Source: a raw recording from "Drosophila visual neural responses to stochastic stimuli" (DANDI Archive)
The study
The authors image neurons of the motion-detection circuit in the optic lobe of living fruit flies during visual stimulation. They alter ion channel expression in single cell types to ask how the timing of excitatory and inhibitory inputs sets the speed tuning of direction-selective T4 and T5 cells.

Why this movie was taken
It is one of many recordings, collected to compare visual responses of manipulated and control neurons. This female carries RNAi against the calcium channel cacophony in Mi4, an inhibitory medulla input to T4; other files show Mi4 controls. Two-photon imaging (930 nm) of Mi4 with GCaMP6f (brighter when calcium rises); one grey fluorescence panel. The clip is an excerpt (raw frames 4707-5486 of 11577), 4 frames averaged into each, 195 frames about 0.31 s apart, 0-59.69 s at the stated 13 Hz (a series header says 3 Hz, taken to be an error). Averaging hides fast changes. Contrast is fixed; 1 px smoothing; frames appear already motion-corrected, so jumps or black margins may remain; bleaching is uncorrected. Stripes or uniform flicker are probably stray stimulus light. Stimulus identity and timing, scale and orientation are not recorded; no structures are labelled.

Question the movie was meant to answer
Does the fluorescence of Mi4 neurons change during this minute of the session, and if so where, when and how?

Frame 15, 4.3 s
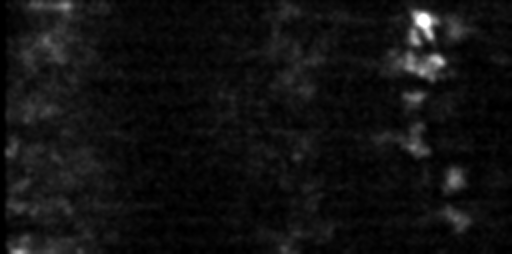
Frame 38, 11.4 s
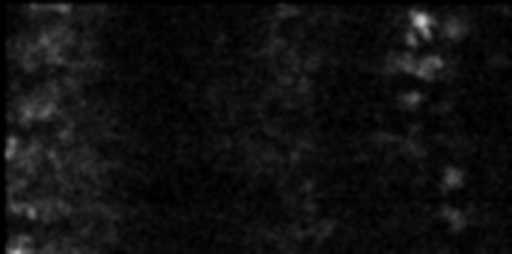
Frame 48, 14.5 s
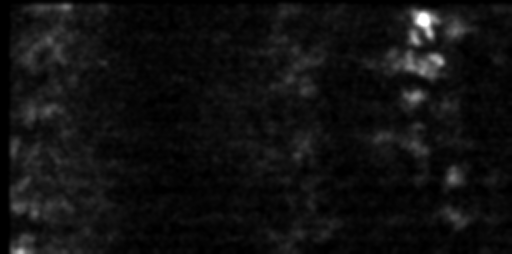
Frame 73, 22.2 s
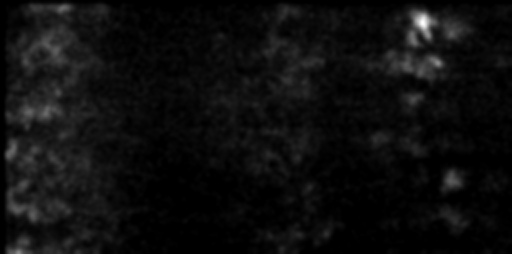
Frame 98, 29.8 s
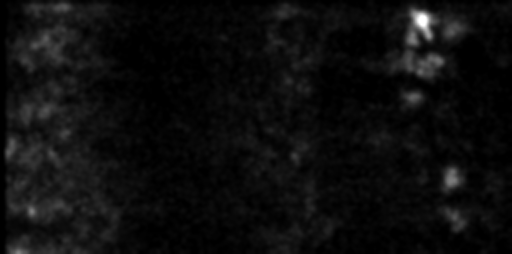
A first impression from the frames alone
Two sets of Mi4-labelled arbors change calcium with opposite sign on one ten-second stimulus cycle. Frames: the patches rise within about a second of each stripe onset (near 3, 13, 23, 33.5, 43.5 and 53.5 s), while the band loses about a quarter of its signal and recovers after the stripes end. Parts of the strip side with the patches. Established: Mi4 is a columnar cell with arbors in several layers and depolarises to brightening, so one cell class might be expected to show one sign. Inference: the two zones could be different Mi4 cells looking at differently stimulated visual positions, compartments of the same cells with local inhibition, another cell type in the driver line, or depth motion locked to the stimulus. Calcium of opposite sign along one Mi4 cell would matter, because its output layer and distal layer would then carry different signals. Related controls reportedly also show both signs, so RNAi is not the obvious cause.

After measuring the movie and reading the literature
Opposite calcium swings in two fly medulla zones
In one fly, two sets of labelled nerve-cell branches brighten and dim in opposite directions in all six ten-second stimulus cycles; a similar but weaker split appears in two of three other flies with several layers in view, and whether both sets belong to the same cells is untested.

Mi4 is a columnar inhibitory neuron with arbors in several medulla layers (established). In this fly the two main labelled zones disagree: the broad band dims in 6 of 6 stimulus cycles (mean -20%), and four of six patch regions brighten in 6 of 6, the other two in 5 of 6. They follow the 0.1 Hz cycle 174 degrees apart; the map repeats between halves of the clip (r=0.90). The top row of the band is an exception, falling in only 2 of 6.

Neither recording nor processing is an easy cause. The clip is 780 of 11577 raw frames, four averaged together. Averaging cannot create opposite ten-second swings, though it hides fast responses; the excerpt holds only six cycles and may not represent the session. One plane cannot tell depth motion from calcium. The tissue does shift by 0.3-0.7 pixel in x at every onset. Frames matched for that shift give the same answer, and patches keep their pattern (r=0.989), but the band's pattern changes somewhat (r=0.947). Depth motion stays at 15%.

Stray light tells something of the stimulus: it is steady during stripes and varies 2-3 times more between them. I infer slow flicker alternating with a steady screen.

Other flies are mixed. Of three with this cycle and several tiers, two lean the same way. In an RNAi fly distal rises 6/6 and a dim proximal part falls 6/6, but the brighter proximal part is flat. In a control the upper tier rises 5/5 and part of the band falls 5/5, but the upper rise vanishes in motion-matched frames. In the third all tiers fall 6/6. So sign is not fixed by tier, nor is RNAi clearly needed. Within one tier signs also differ: in control 15982164 one part rises 5/5 while another falls 3/5; in control 15982858 one part of the band rises at 7/7 light steps while another falls at 6/7, or 4/7 without background subtraction.

I favour, at 42%, cells that respond with different sign by visual position. This resembles CT1, which falls to ON in its centre and rises around it (PMC8371135). Against it, both modulations peak in the same rows (r=-0.77), which suggests shared columns, though smooth profiles make this weak. Opposite signs within single Mi4 cells get 17%: no cell was traced, and a second labelled cell type is equally open.

The source paper could not be opened and the record is silent. What remains new is narrow: Mi4-labelled tiers can swing oppositely, clearly in one fly. Sparse labelling with a red marker would decide.

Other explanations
(a) Compartments of the same Mi4 cells with opposite sign: about 20%. For: same rows; distal up/proximal down in main and, partially, 2 of 3 other flies. Against: 15982866; the row match is weak (smooth profiles, about 1 in 14 by circular shift); band-patch fluctuations are not row-specific (0.13 at the same row, 0.12 at +3 rows); no cell traced. (b) Second labelled cell type in the driver line: about 20%. For: sparse, compact, bright patches unlike the mottled band. Against: three tiers are also seen in 15982866 with one common sign. Driver line not readable; untested. (c) Stimulus-locked depth motion: about 15%. For: lateral shift in 6/6 cycles, band pattern changes, and in 15982481 motion matching removed the upper rise. Against: in the main movie matching changes nothing and patch pattern holds. Not excluded. (d) Stray light, bleaching, scaling: about 3%; equal mean background and opposite signs in one frame argue against.

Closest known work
Nearest opened: PMC8371135 (passages). CT1 decreases to ON bars in its receptive-field centre and rises to ON bars around it; Tm9 receptive fields vary in size. Same: sign within one cell type depends on visual position. Differs: not Mi4, no layer comparison. PMC6845231 (passages): layer-by-layer calcium and glutamate in Mi1 and Tm3 under 5 s flashes; decreases are stronger in dendrites than outputs when GluCl is blocked. Differs: not Mi4, drug or mutant needed. PMC13211874 (passages): C2 and C3 weaker in proximal layers, not opposite. PMC5435463 (passages): Mi4 unicolumnar input to T4, anatomy. PMC13643278 (passages): ion channels differ by compartment, no Mi4 sign. Left as new: only that Mi4-labelled tiers can change oppositely on one slow stimulus cycle (this fly 6/6 cycles; partial in two others).

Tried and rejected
In-plane motion as sole cause: rejected for the main movie, not for the upper tier of 15982481. Stray light as cause: rejected for the main movie; in 15982858 it does affect the result. ON/OFF sign from stray light as luminance proxy: no conclusion. Row-matched band-patch fluctuations: 0.36 fell to 0.13, not specific, after row-wise background. RNAi as needed cause: not supported, since control 15982481 leans the same way, though with the motion caveat. Corrected from my first draft: "0 of 4 robustly" understated the repeats, and the size of the 15982858 rise was misstated (mean +51% with background subtracted, +6 to +117% per step).

